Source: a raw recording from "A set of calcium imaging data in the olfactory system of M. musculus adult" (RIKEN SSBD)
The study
In vivo two-photon GCaMP imaging of the adult mouse olfactory system (sensory neuron cell bodies, their axon terminals in glomeruli, mitral/tufted cells), comparing activity during nasal airflow and during odors at several dilutions.

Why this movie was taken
It is one recording of many in that collection, not chosen for what it shows, so it may be uneventful. It films GCaMP3 in mitral/tufted cells (dendrites in glomeruli, inferred) of a living, tracheotomized mouse under artificial sniffing, one cycle per 0.6 s (inferred). Odor: guaiacol 1:1000 (inferred from the file label), for 12 s. Stimulus times are not recorded; onset near 55 s is inferred from sampled trials of the series, so offset would be near 67 s. Both panels show the same 398 x 24 µm strip, 0.66 µm per pixel. Top: gray fluorescence, lightly smoothed. Bottom: blurred dF/F against the 48-53 s mean: black no change, red +30%, yellow +80%, white +150% or more, blue -25%, cyan -50%. Detector offset is not subtracted; motion and bleaching are not corrected. The 259 frames, 0.108 s apart (each a mean of 3 scans), cover 48.0-75.9 s of an 81 s recording. No structures are labelled.

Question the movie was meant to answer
Does fluorescence change around the odor exposure or with the sniff cycle and, if so, where along the strip and with what timing?

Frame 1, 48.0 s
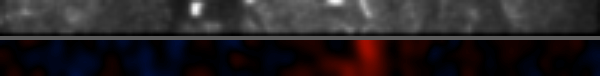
This strip probably crosses several glomeruli, where the apical dendritic tufts of mitral and tufted cells receive glutamate from olfactory sensory axons. Each glomerulus collects axons from neurons expressing one odorant receptor type, so an odor should drive some tufts and not others. Periglomerular and short-axon cells shape that drive through inhibition. GCaMP3 reports the calcium that enters dendrites through NMDA receptors and voltage-gated channels as they depolarize. It responds over hundreds of milliseconds, so activity in successive 0.6 s sniffs may partly fuse. Sensory neurons also sense airflow pressure, so artificial sniffing can drive the circuit without odor. The experiment asks what guaiacol, expected near 55 s, adds to that.

The circuit is now in its pre-odor state, and most of it sits near baseline. Patches of textured, moderately fluorescent neuropil, plausibly glomerular tufts, are separated by darker gaps; a few very bright compact bodies could be somata or strongly labelled dendrites. One territory is already active: along a thin bright process right of the middle, calcium signal is about 15-20% above its own 48-53 s mean, extending weakly into the neuropil to its left. Spontaneous bursting or airflow drive could explain this; a small tissue shift across the bright process could mimic it, and one frame cannot separate them.

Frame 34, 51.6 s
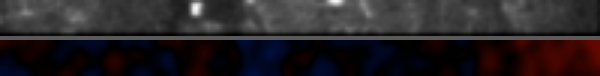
The circuit is already following the sniff rhythm, before any odor is expected. The far right neuropil rises and falls once every 0.6 s, swinging about 12% from trough to peak around its mean, and the neuropil just left of it does so more weakly. Pressure-sensitive sensory neurons, which other work considers the main source of respiration-locked bulb activity (PMC8007577), would drive tufts this way; traces of odor in the room air are an alternative. The tissue moves far too little at the sniff rate to produce the swing.

The thin process right of the middle behaves differently. Its calcium fell from a peak about 20-25% above its mean at 48.1 s to near the mean by about 48.8 s, sat roughly 7-10% below it from 49.7 to 51.2 s, and has climbed back to about the mean at 51.6 s. It fades and returns in place over several sniffs while the compact bright bodies hold steady, so neither a sideways shift nor sniff drive explains it. Spontaneous bursting of a mitral or tufted cell, perhaps shared weakly with its glomerular partners, would fit. The low stretch need not be inhibition, because the early burst raises the reference mean.

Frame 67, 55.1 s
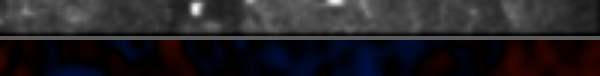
The circuit is still showing only ongoing activity, with no clear guaiacol response by 55.1 s. The thin process right of the middle went through a second calcium episode: it rose from about its mean at 51.6 s to roughly 20% above it at 52.3-52.4 s, returned to the mean by 53.0 s, fell to about 10% below by 53.9 s and has crept back to the mean. Adjacent neuropil on its left joined weakly, as expected if tufts in one glomerulus share excitation. A rise and fall lasting nearly 2 s, repeated about 4 s after the first, favours intermittent bursting, with calcium clearing in between. The low level between episodes is probably simply the process at rest.

The far right neuropil keeps oscillating with every 0.6 s sniff, now about 9% from trough to peak, on a level that sagged by several percent between 53.4 and 54.3 s and then recovered. Airflow drive therefore continues steadily up to the expected odor onset. The burst in the thin process spans about three sniffs, so the two rhythms look independent: one imposed by airflow, the other probably generated within its own cells or glomerulus.

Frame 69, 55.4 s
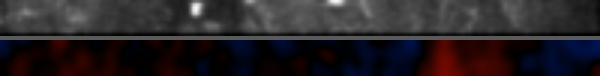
A new dendritic territory has switched on between the thin process and the far right neuropil, and it may be the first guaiacol response. Calcium there was at its mean at 55.1 s and barely higher at 55.2 s, then about 12% above it along the left side by 55.4 s and 5-8% to the right. The active zone spans about 60 µm, within the usual range for mouse glomeruli, whose median effective diameter is about 78 µm (PMC12686850), and its fine processes brighten in place, which argues against a sideways shift. Receptor-matched axons releasing glutamate onto tufts that share one glomerulus would give such a fast, bounded rise. The timing fits the inferred onset, and the step already exceeds this territory's earlier sniff-by-sniff swings of a few percent, but a spontaneous burst remains possible until it persists or repeats.

The thin process does not join in. The far right neuropil falls from about 3% above its mean to 3% below, which is simply the downswing of its regular 0.6 s sniff cycle, so there is no sign of interglomerular inhibition in it.

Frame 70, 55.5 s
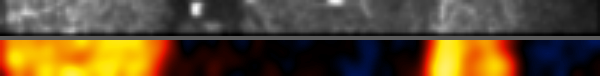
Guaiacol has probably now recruited a second, larger group of mitral/tufted dendrites, at the left end of the strip. Calcium there goes from near its mean at 55.4 s to roughly 60-90% above it one frame later, almost uniformly across about 110 µm, enough for one large glomerulus or two neighbours. The first territory climbs from about 10% to 60-95% in the same frame, so the two groups are now level and the first one's lead is less than a tenth of a second. Neuropil brightens in place in both while the compact bodies hold still, so movement is unlikely.

Such an abrupt, bounded rise suggests a synchronous burst: receptor-matched axons release glutamate together within one sniff, and spillover and electrical coupling within the glomerulus, known from other work, probably recruit the remaining tufts. The small lag could reflect different receptor affinity or input latency. Two separated territories igniting within one sniff near the expected onset strengthen the odor reading, though a single sniff cannot prove it. The middle neuropil stays near its mean and the thin process slightly below, consistent with selective input; inhibition is not demonstrated.

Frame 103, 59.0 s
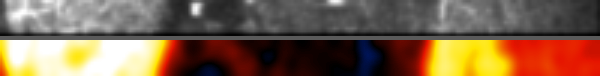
The circuit is now holding a sustained, glomerulus-selective response that beats with every sniff, which makes a guaiacol response much more likely than a spontaneous burst. The left dendrites reach about 185% above their mean at 56.3 s and then swing between roughly 135% and 180% each 0.6 s, so each inhalation delivers a fresh volley of glutamate that GCaMP3 only partly smooths. The right territory reaches a similar peak but swings little at first, as if driven continuously or near the limit of its response, then loses ground from about 57 s; its sniff peaks fall to about 100% by 59.2 s, with deeper troughs between them. Sensory neuron adaptation or presynaptic inhibition of their terminals could reduce drive differently in each glomerulus.

The far right neuropil joins at 55.6 s, a little after the others, and settles at about 40% while swinging between 27% and 50%, roughly double its pre-odor oscillation. It does not decline with its bright neighbour, so scattered light is an unlikely sole cause. Within each sniff the right territory peaks first, the left about 0.1 s later and the far right slightly after that, as expected if each receptor type has its own response latency.

The thin process makes no further burst. It stays about 5-10% below its mean, the level it already held between bursts, so only a loss of bursting is visible, not a fall below rest.

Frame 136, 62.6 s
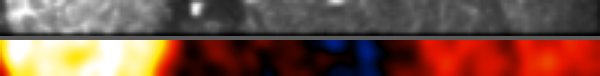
The right territory's guaiacol response is winding down while the left dendrites stay strongly driven, well before the expected offset near 67 s. Sniff peaks in the right territory fall from about 100% above its mean at 59.2 s to 60% by 60.4 s, 42% by 61.6 s and 34% by 62.3 s, and the swing within each sniff shrinks with them. A decline spread over several sniffs, longer than GCaMP3 typically takes to decay after a brief burst, means that each inhalation is delivering less glutamate rather than the drive stopping at once.

The left dendrites keep answering every sniff, with peaks easing from about 175% to 160% and troughs from about 135% to 120%, so odor has not disappeared. Their loss is real but small, and the colour map, which saturates at 150%, hides it. Adaptation or presynaptic inhibition evidently acts far more strongly on the right input. In other work, sensory neurons most sensitive to an odor fire only a few spikes at saturating concentration and then go silent (PMC8369031), which could explain a territory that led the response and then faded.

The far right neuropil still swings between about 25% and 48% with each sniff as its neighbour fades, which supports an independent glomerular response over scattered light. The thin process stays at its quiet level without bursting.

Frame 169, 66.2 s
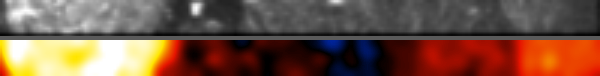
The three responding dendritic groups are separating further while the odor should still be on, so each glomerulus follows its own time course. The right territory keeps losing calcium, from about 30% to roughly 20% above its mean, a much slower decline than its fall before 60.8 s. Small sniff-by-sniff ripples of about 5% persist on it, so a small residual glutamate drive remains after the strong early phase.

The far right neuropil instead holds an average near 40%, swinging between about 25-30% and 50% with every sniff, and its border with the fading neighbour has sharpened. Its sniff response is as large as it was soon after onset, so this input shows no adaptation over about 10 s. Local adaptation or presynaptic inhibition of the right input fits this divergence better than a bulb-wide loss of drive. There is no need to invoke release from lateral inhibition, since the far right group does not clearly rise.

The left dendrites also answer every sniff, with peaks easing only from about 160% to 152% and troughs from about 120% to 110%. Slow adaptation is therefore present there too, but much milder than in the right territory. The thin process remains at its quiet level and still does not burst.

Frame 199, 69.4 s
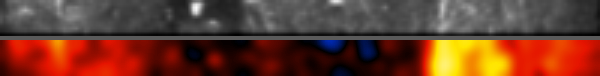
The guaiacol drive is ending in the left dendrites, while the right territory switches back on. The left tufts give one last full sniff response, about 150% above their mean at 67.1 s, and the next one fails. Calcium drops to roughly 70% by 67.8 s, 42% by 68.2 s and 30% by 69.4 s, with one narrow process clearing more slowly and only small sniff ripples remaining. A fast fall with a slow tail, starting near the expected offset, fits the main glutamate volleys stopping while GCaMP3 and residual calcium decay.

The right territory reaches its lowest level, about 12%, between 68.0 and 68.6 s, then returns one sniff at a time: a peak of about 47% at 68.8 s, a partial fall to 26%, and a second, larger rise past 70% at 69.4 s, brightest along the same left side that led at onset. Because each step is locked to a sniff, inhaled air is driving it again, so its earlier fade was not permanent loss of responsiveness. Sensory neurons silenced by strong odor may be recovering as concentration falls; release from lateral or presynaptic inhibition could also contribute.

The far right neuropil holds at about 32-44% after offset, but its sniff swing shrinks from about 20% to under 10%, so its calcium is sustained while the sniff-by-sniff volleys weaken. The thin process stays at its quiet level.

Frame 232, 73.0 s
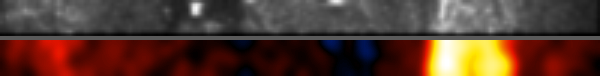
The right territory's dendrites are now in a sustained, sniff-locked after-response, while the other two responding groups wind down. Its sniff peaks build over about five inhalations, from 84% above its mean at 69.5 s to 107% by 70.7 s and 115-119% from 71.9 s, with troughs rising to about 70-75% in between, strongest along its left side. Fresh calcium with every sniff means that inhaled air keeps driving the sensory axons; activity circulating only within the glomerulus would not beat this way.

A plausible cause is residual guaiacol acting on high-affinity receptors: in other work, the most sensitive sensory neurons fall silent after a few spikes when odor is saturating (PMC8369031), and they could fire again as concentration falls. This territory's early lead, fade and return would fit. Incomplete clearance of odor from the nose is known from other artificial-inhalation experiments (PMC6597857). Release from inhibition could add to it.

The left dendrites decay slowly from about 30% to 15-25%, their narrow process lagging, and still ripple with each sniff, about 0.1 s later in the cycle than during the odor, as a weaker input might. The far right neuropil finally falls, from about 40% to roughly 10-16%, while its neighbour stays bright, further evidence against scattered light. The thin process remains slightly below its mean.

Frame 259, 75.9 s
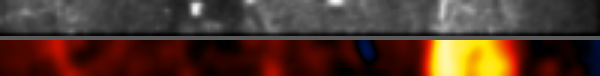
The right territory's dendrites are still in their after-response when the movie ends, about 9 s after the expected offset. Calcium there swings between about 75% and 120% above its mean with every sniff, without any decline, so each inhalation renews the drive. Residual guaiacol on sensitive receptors still fits best; release from inhibition may help, but by itself would not supply the sniff-locked excitation.

The thin process right of the middle bursts again, its first clear episode since the odor arrived. It brightens in place from about 73.9 s, peaks near 74.5 s at roughly 8% above its mean, some 14% above its quiet level, and has subsided by 74.9 s. The burst is smaller than the two before the odor but has the same place and a similar slow rise and fall over more than one sniff, so the cell or its glomerulus has probably regained its spontaneous activity.

The left dendrites continue their decay without interruption; small sniff-locked ripples carry them between about 15% and 27%, sinking to 12-20% by the end. The far right neuropil settles close to its mean and keeps only a small sniff oscillation, much as before the odor. Guaiacol thus leaves one glomerulus active while its neighbours return toward rest.

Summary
In the olfactory bulb, receptor-matched sensory axons excite mitral/tufted dendrites within each glomerulus, while local interneurons restrain them. GCaMP3 reports the resulting dendritic calcium. Before the odor, the far right neuropil already oscillated with each 0.6 s sniff (about 10% trough to peak), probably driven by airflow, and one thin process near the middle burst twice (48.1 and 52.4 s).

At 55.4 s a right territory about 60 µm wide switched on, the left dendrites (about 110 µm) followed within a tenth of a second, and the far right joined at 55.6 s. All three then beat with the sniffs. The left peaked near 185%, eased to about 150% by its last full sniff at 67.1 s, then fell to 30% by 69.4 s. The right territory peaked near 180%, faded to about 20% by 66 s, then returned sniff by sniff from 68.7 s and swung between 75% and 120% to the end. The far right averaged about 40%, outlasted the odor by about 2 s, then returned close to its mean. Glomeruli sharing one odor exposure thus followed different drive and adaptation.

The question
The movie answers both parts. Fluorescence rises near the inferred onset in three places: 0-110 µm from the left end, about 283-340 µm, and beyond 340 µm, while the middle changes little. The 55.4 s frame shows the first territory starting, 59.0 s the selective plateau, 69.4 s the left decay with right reactivation, and 75.9 s the persistent after-response. All three groups are sniff-locked at a 0.60 s period: the far right clearly before odor and more strongly during it, the left by about 40-50% trough to peak during odor, and the right most strongly after offset. Within a sniff the right peaks first, the left about 0.1 s later, the far right about 0.05 s after that. Three repeat trials show the same onset, fade, return and order of peaks. Image motion at the sniff rate is too small to cause this. Stimulus times are inferred and no odor-free trial was available, so causation by guaiacol is very likely but not formally proven.

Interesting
1. The right territory leads, fades during the expected odor, then returns from 68.7 s for at least 7 s. The most sensitive sensory neurons can fall silent at saturating odor (PMC8369031) and may recover as guaiacol clears; its sniff-locked return favours renewed sensory drive over circulating bulb activity. Other work finds that suppression of these cells mostly mirrors lost glutamate input rather than inhibition (PMC8059884). The pattern is reproducible; the cause is a guess. Imaging axon terminals across dilutions, then blocking GABA receptors, would test it.

2. Each glomerulus has its own time within the sniff, and odor moves it: the far right's peak shifts about 0.05-0.1 s later when odor is added to airflow. The bulb could thus carry odor identity in timing as well as in which tufts respond. The shift is clear; whether it comes from receptors or inhibition is not. Varying airflow without odor would help.

3. The thin process stops bursting at odor onset and bursts again only at 74.5 s. In the three repeat trials it also bursts before the odor and never during it. Its level does not fall below its own resting level, so lateral inhibition, or loss of the input that triggers bursts, is plausible but unproven. Blank-air trials and block of GABA receptors would separate these.

